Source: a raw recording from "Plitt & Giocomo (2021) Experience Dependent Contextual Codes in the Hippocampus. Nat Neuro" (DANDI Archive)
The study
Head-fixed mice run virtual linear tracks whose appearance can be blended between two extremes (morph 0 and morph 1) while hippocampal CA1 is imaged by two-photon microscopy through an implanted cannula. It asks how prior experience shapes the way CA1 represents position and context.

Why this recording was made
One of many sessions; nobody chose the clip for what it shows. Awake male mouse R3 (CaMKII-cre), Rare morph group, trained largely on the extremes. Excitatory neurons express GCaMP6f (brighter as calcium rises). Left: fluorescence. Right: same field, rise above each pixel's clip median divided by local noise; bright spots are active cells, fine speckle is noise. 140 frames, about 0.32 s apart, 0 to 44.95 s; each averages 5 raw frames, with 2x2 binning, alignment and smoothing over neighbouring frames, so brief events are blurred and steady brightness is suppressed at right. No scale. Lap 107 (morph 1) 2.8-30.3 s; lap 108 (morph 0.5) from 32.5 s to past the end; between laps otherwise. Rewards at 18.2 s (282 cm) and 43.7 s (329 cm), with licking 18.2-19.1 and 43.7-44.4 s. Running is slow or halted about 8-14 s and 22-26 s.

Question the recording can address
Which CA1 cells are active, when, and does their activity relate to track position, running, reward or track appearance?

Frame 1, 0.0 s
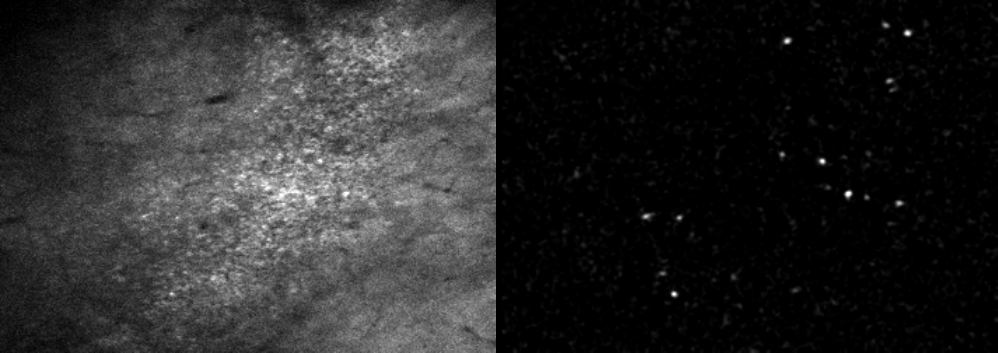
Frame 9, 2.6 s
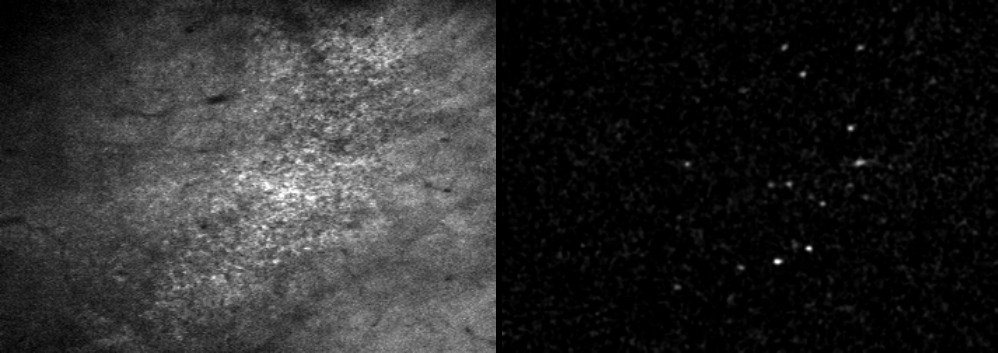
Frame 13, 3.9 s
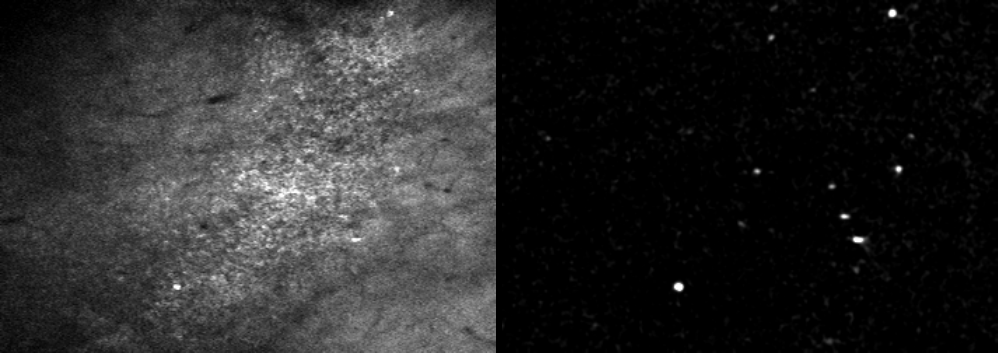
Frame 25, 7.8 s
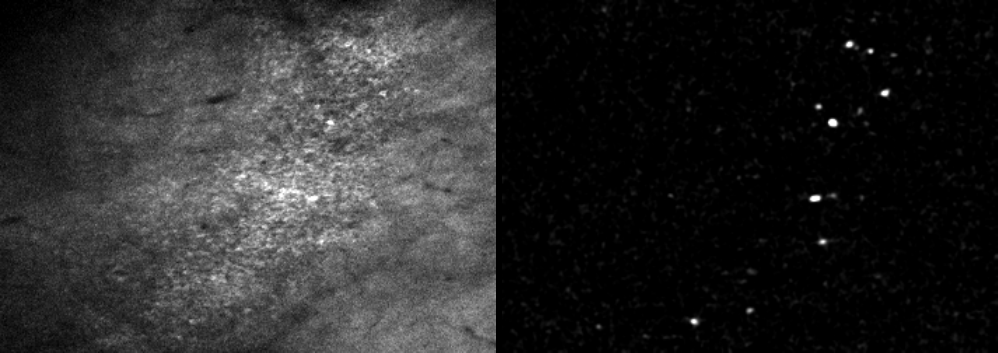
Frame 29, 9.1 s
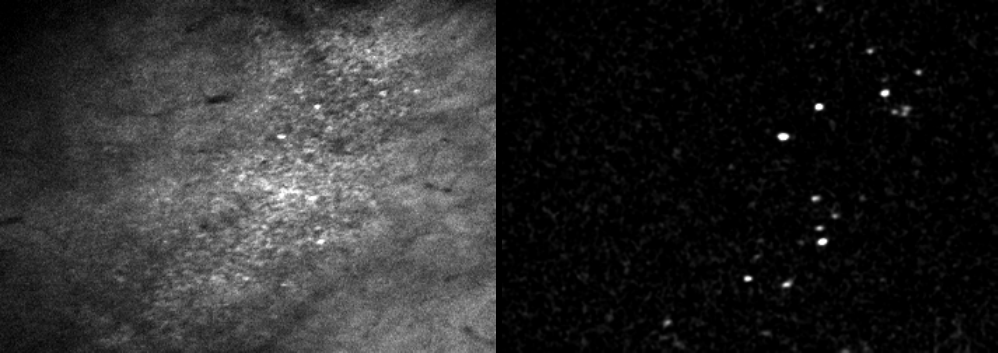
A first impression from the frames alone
Two of the strongest between-lap cells before lap 107 fire again just after lap 107 ends. Two of the brightest sites at 0.0 s, between laps, match two sites that are strong at 30.7 s, about 0.4 s after lap 107 ended. In the sampled frames of lap 107 they are not prominent, and the flank cell fades by about 1.0-2.3 s. Lap 107's strong onset neuron lies beside the lower-end site and appears to be a different cell. My notes treated the between-lap activity as unclassified turnover. This recurrence suggests that CA1 may have a small set tied to the inter-lap state, such as the blank or teleport scene, elapsed time or trial end. The rest of the two between-lap sets differed, and two matches among many active cells could be chance. I matched sites by eye.

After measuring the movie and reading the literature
A few hippocampal cells fire around lap ends
In one short clip, 5 of 240 active sites in a mouse's hippocampus lit up in both gaps between virtual-track laps and stayed below threshold on the track, much as other cells mark a particular stretch of the track itself.

Three needed tests could not be run or came out against the strong reading. Aligning all lap ends of the session is impossible with this clip. Counting only frames from 0.3 s after the lap end leaves one exclusive cell, within chance. No other mouse repeats the finding: 0 of 4, once windows are equal.

What is seen is smaller but real. The two neurons picked by eye are the same at both times, to within about a pixel. A brighter neighbour of the flank cell at 30.7 s is a different neuron. Of 240 active sites, six fired in both gaps and five of those stayed below threshold on the track; sliding the gap windows through the clip never gave more than four. If track silence is not required, the excess is weaker, p = 0.072. The five fire in a kept order, exact p = 0.033.

Timing shows what kind of cells these are. Three of the five, including both named cells, begin to rise in the last frame or two before lap 107 ends; two rise about a second after it. The first three may be lap-end cells, or post-lap cells whose rise was spread backwards by frame smoothing. Matched 50-cm stretches of the two laps share up to three exclusive cells each, so the gap resembles one more place in the task. Movement, saturation and repeated frames do not explain it, although the second gap includes the fastest running.

Processing matters. Each frame averages five raw frames and is smoothed with its neighbours, blurring the boundary by several tenths of a second; baseline subtraction per clip hides steady activity. Neither would place two separated transients in one cell. The excerpt is the larger limit: two gaps, the first cut by the clip start, and lap 108 not finished, so track silence rests on one full lap and part of another.

The same mouse's other session has its own ordered gap set, but the five cells here were not gap cells there. Cause is untested: scene, time, distance and trial end remain open.

The nearest paper opened, PMC12229899, already reports CA1 coding dense at track ends and sequences extending sparsely into a grey between-lap zone. The source paper could not be read. What is left is a lead: in 3 of 3 usable movies, gaps after laps of the same appearance matched best. It shrinks when cells active before the lap end are removed, R5 gives only a weak match after same-appearance laps, and order confounds two of the three movies.

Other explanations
1. End-of-track place cells carried across the boundary by slow calcium decay and 1-2-1 frame smoothing: about 0.25 as the main account. For: 3 of 5 cells, both named ones included, begin to rise in the last frame or two before the lap end, though smoothing can spread a post-lap rise backwards; several R3_493 gap cells are strong on track. Against: 2 of 5 rise only about 1 s after the lap end, and the named cells peak after it.
2. Chance matching among active cells: about 0.07. For: p = 0.072 for all shared cells. Against: 0 of 139 shifts reached 5 exclusive cells.
3. Running or movement: about 0.03. The second gap contains the clip's fastest running (47 cm/s), so speed is not fully matched; but the first gap is slower (17-27 cm/s) than many silent track periods, silent at 35 cm/s, and image correlation is normal.

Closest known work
Nearest: PMC12229899 (Sosa, Plitt & Giocomo 2025), passages opened. Same lab, CA1 imaging on a 450 cm VR track with a grey teleport zone. It identified place cells including teleport activity; track-relative coding was densest at track start and end, and reward-relative sequences extended sparsely into the teleport. Same: ordered CA1 activity at lap ends and between laps. Different: its question is reward reference; dependence on preceding track appearance in the gap was not found in the passages read. 
PMC11964937 (2025), opened: activity in a 2-s dark teleport closes a ring-like CA1 manifold; different in being a population embedding. 
PMC12173461, opened: VR teleport task, no such result in passages read. 
PMC7229120 and PMC10712950: search abstracts only; trajectory-dependent cells and time/distance cells. 
What is left as new: only the untested lead that the gap ensemble depends on the preceding track.

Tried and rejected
A dedicated gap-cell class: R3_493 images the same field, but 0 of the 5 cells were gap-active there and 2 of 5 were active on track. Registration was approximate and activity base rates are low, so this is a weak test. 
R4 as a repeat: rejected with equal windows. 
Earlier statement that the named cells are flat before the lap end: withdrawn for the last two frames. 
Earlier statement that speed was matched in both gaps: withdrawn for the second gap. 
A last literature search was refused.

